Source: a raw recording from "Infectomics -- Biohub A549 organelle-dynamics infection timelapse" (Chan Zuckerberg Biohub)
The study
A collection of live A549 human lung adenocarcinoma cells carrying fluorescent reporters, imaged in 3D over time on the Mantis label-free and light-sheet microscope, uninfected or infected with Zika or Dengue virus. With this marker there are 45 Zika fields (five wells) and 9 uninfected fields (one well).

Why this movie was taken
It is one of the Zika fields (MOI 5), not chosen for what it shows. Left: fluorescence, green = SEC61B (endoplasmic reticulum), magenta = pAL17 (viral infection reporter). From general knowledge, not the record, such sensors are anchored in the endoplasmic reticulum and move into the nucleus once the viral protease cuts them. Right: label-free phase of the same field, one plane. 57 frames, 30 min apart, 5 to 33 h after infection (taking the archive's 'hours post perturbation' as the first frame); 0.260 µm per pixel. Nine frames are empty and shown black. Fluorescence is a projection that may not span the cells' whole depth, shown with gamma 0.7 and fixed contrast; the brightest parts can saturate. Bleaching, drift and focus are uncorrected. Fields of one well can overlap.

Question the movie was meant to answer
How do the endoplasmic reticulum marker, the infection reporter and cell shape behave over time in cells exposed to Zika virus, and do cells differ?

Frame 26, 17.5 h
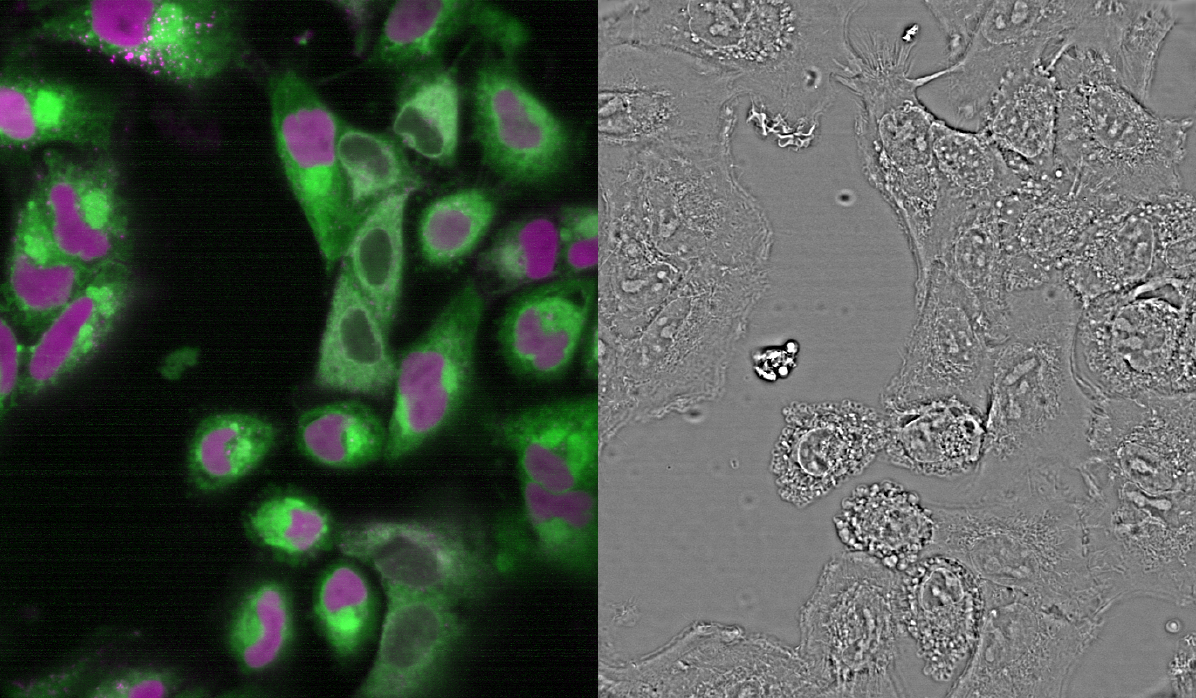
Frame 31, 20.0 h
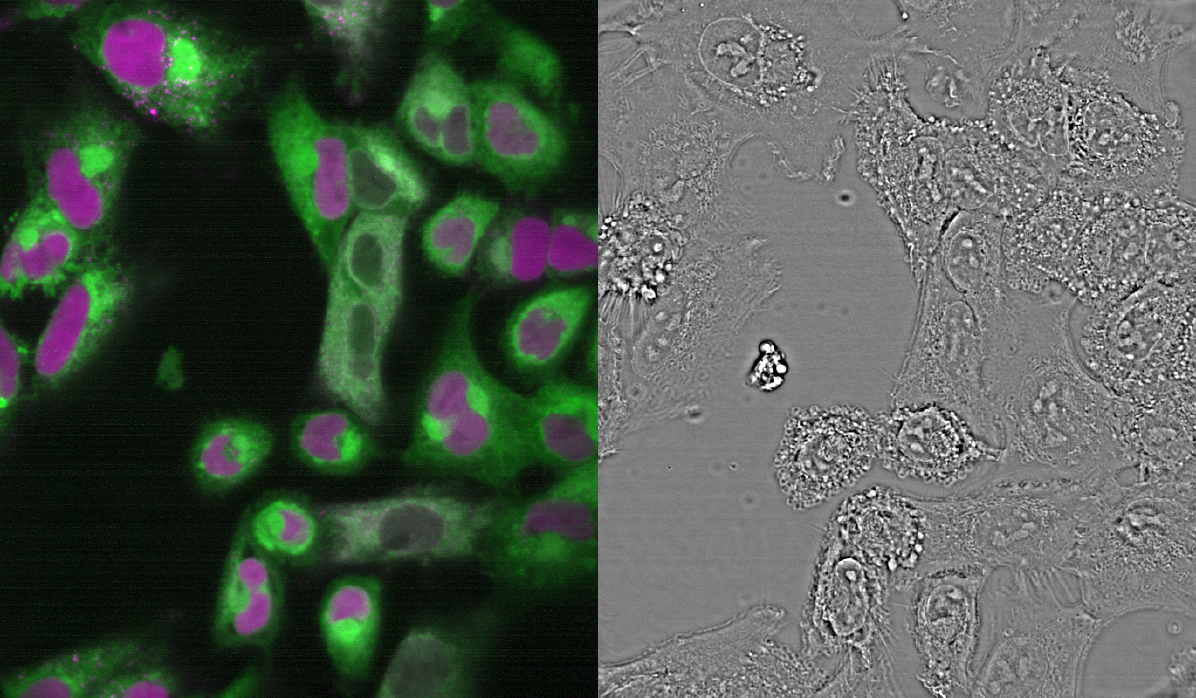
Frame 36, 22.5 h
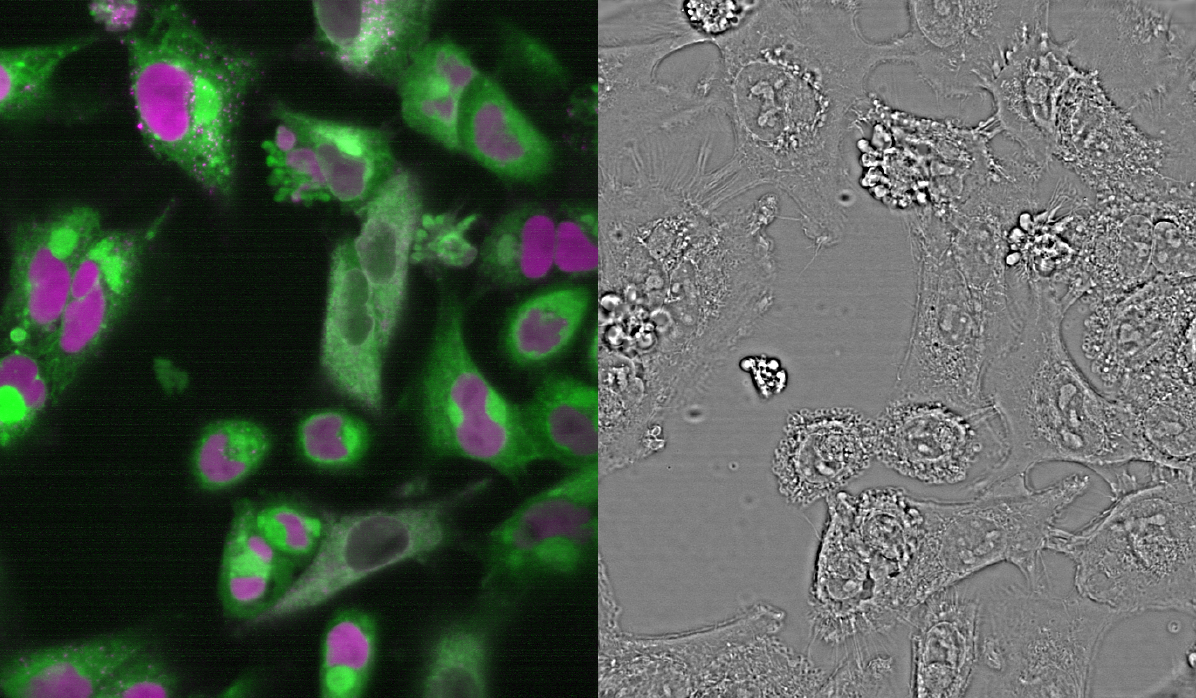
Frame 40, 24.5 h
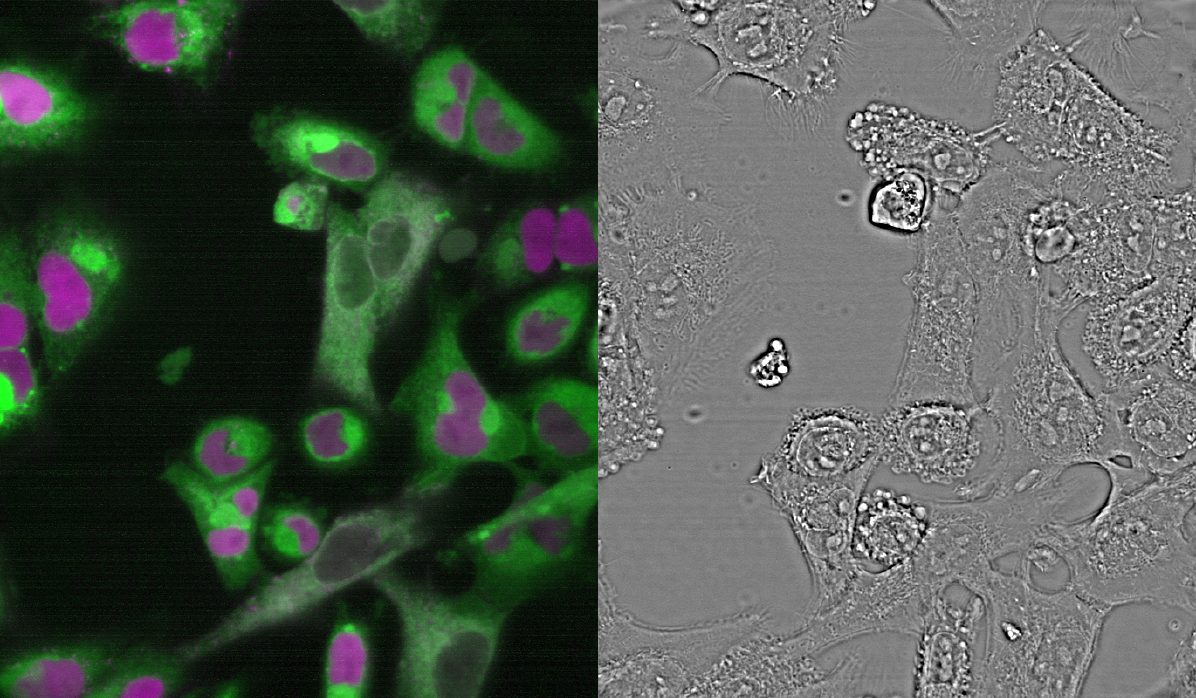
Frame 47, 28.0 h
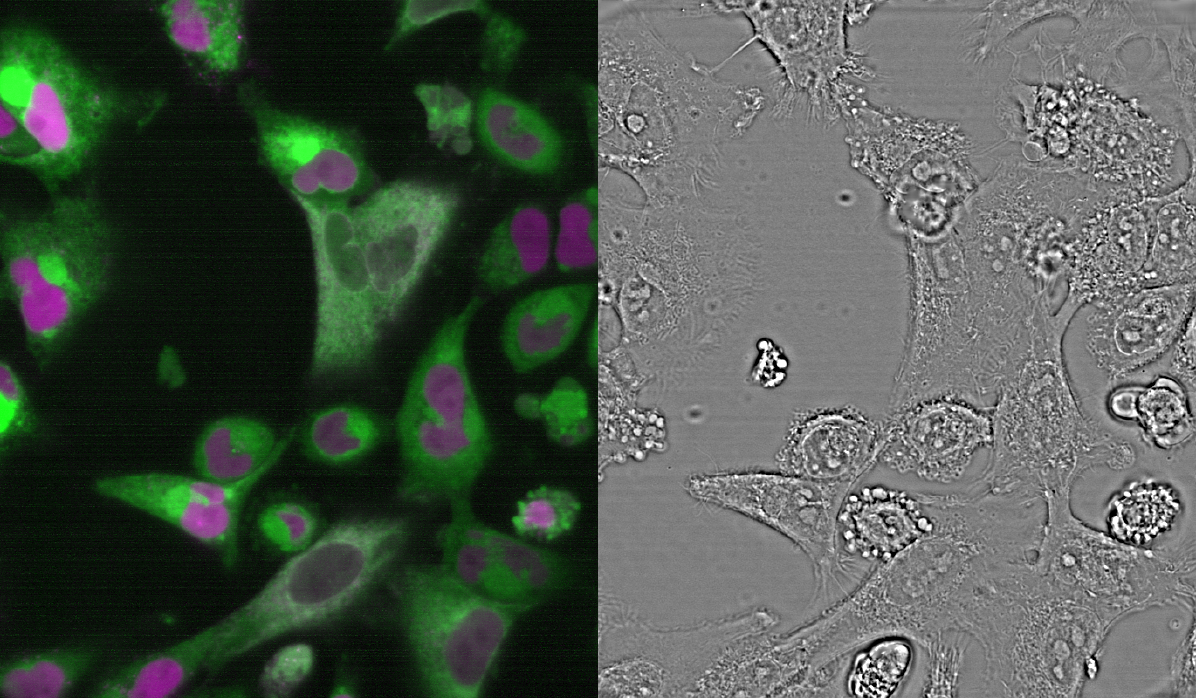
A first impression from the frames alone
A sister pair stays pAL17-poor despite hours of contact with positive and dying cells. Seen: both nuclei stay dim and the ER diffuse from 16 to 33 h. During this time the pair touches the upper central cell that dies, carries a corpse against its edge, and the right sister's arm approaches the very pAL17-rich upper-right cell at about 31 h. The mother was also pAL17-poor from 5 h. Inference: at MOI 5 with infected contacts, a shared inherited state (escape at entry, interferon response, superinfection-like block or a faulty sensor) is more economical than two independent escapes. The cause is unknown.

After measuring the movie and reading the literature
Two sister cells still look uninfected at 33 hours
In one Zika-exposed field where 13 of 15 measured nuclei carried the infection signal at 32.5 hours, the other two belonged to sisters that had looked uninfected since their birth at 16 hours, but one pair cannot show whether they inherited resistance.

The test that would decide this, staining these cells for viral RNA, NS3 and an interferon-induced protein, cannot be run on an archived movie. What follows concerns one sister pair and shows appearance, not cause.

Most cells in this Zika field follow one course. The protease reporter leaves the endoplasmic reticulum for the nucleus, and the ER gathers into a bright mass. One small family does not. Its mother has a nucleus darker in reporter than her cytoplasm in 12 of 12 measured frames. She is round at 15.5 h and gives two daughters at 16.0 h, so the sister relation is seen.

In 18 measured frames each, both daughters stay low to 33 h (double ratio 0.74-1.29 and 0.88-1.32) with diffuse ER. At 32.5 h they read 0.78 and 1.16; the other 13 measured nuclei of the field read at least 3.3, and 14 uninfected cells read 0.84-2.39. The measure catches a cell converting late, from 1.28 to 3.34, but that cell left the uninfected range only after about 30 h, so early conversion can be missed. The right nucleus does brighten in the last three hours, in all three ways of measuring it. A similar rise at 27-28 h reversed, so its meaning is open. The projection could hide a weak nuclear signal, but not one like the neighbours'.

A faulty sensor is unlikely: the reporter is present and ER-like, and the independent ER sign is missing. Cells poor in reporter but with clumped ER exist in other wells.

The inherited-state reading is not established. If the mother was uninfected at 15.5 h, both daughters are born uninfected into the same spot, so agreement is expected. Of two reporter-negative mothers dividing here within about 1.5 h, one family stayed negative and the other converted by 21-23.5 h, though that second mother may have carried unseen infection.

Across five Zika fields, 57 hand-picked nuclei gave a ratio at 32.5 h. Five lay within or below the uninfected range: this pair, two young reporter-poor A3 sisters, and one dim A4 cell at its very top. That is too few, and too enriched for survivors, to test clustering by lineage.

The record has no paper. Reporter translocation and ER clumping are known, as are interferon restriction of Zika in A549 and transiently heritable interferon responses in mouse cells. One study recovered no uninfected cells late, a warning that reporter-negative need not mean virus-free. The best account, at about 62%, is an escaped mother whose daughters were not productively infected later.

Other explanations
1. Slow or very late infection, the right sister perhaps starting at 31-33 h: about 20%. For: right nucleus brightens in three measures; a spindle cell converts only at about 30-31 h. Against: earlier reversible rise, no ER clumping, left sister flat.
2. Heritable refractory state (interferon-primed or other): about 10%. For: both sisters agree. Against: n = 1 pair, shared place and start, no interferon measurement. Of two reporter-negative mothers in this field that divided within about 1.5 h of each other, one family stayed negative and one did not: the mother just above (1.36 at 16.5 h, within the focal mother's range) had two daughters that converted (3.08 at 21.0 h; 3.97 at 23.5 h). She may already have been infected, as one daughter had clumped ER (2.04) at 17.5 h.
3. Faulty or uncleavable sensor in an infected lineage: about 5%. Against: reporter is plainly expressed and ER-like, and ER clumping is absent too. Reporter-poor cells with bright ER clumps exist in A3 and B4; this pair does not resemble them.
4. Superinfection-like block: about 2%; no sign of an earlier infection.
5. Focus, projection or display artefact: about 1% for the whole pattern, though it may explain the late rise of the right nucleus.

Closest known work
NEAREST: PMC9640912 (opened, passages): ER-anchored flavivirus protease reporter filmed in DENV-infected U2OS cells; it moves to the nucleus from about 8 h and mock cells stay low. Same readout; the passages read report no sister pairs. Left as new: one directly seen Zika-exposed sister pair staying negative.
PMC10754076 (opened, passages): Zika concentrates ER in bright perinuclear compartments. Same ER sign, absent in this pair.
PMC5826272 (opened, passages): single-cell RNA of DENV/ZIKV cultures, extreme variation in virus load; no uninfected cells were recovered from infected cultures late, which speaks against assuming that reporter-negative means virus-free. No lineage.
PMC9910831 (opened, passages): transiently heritable interferon-responder fate in mouse fibroblasts given poly(I:C). A possible mechanism; no Zika, sisters inferred from proximity.
PMC7290589 (opened, passages): type I interferon strongly restricts Zika in A549; bulk.
PMC6299096 (abstract only): similar sister fates under cisplatin.
PMC7349056 (abstract only): RIG-I senses Zika in A549.

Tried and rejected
Hand-placed N/C alone was noisy, so a double ratio with an ER ring was used. Automatic segmentation failed in some frames and served only as a check. Late conversion of the right sister: not established, not excluded. Sensor failure: weakened by expressed ER-like reporter and unclumped ER. Counting positive-positive sister pairs as proof of inheritance: rejected, because almost all cells become positive. A chance calculation from MOI 5 was not used, since effective dose per cell is unknown. Two early A3 neighbours may be sisters with different outcomes (one nucleus turned purple, one stayed dark), which would speak against inheritance, but their division was not seen.

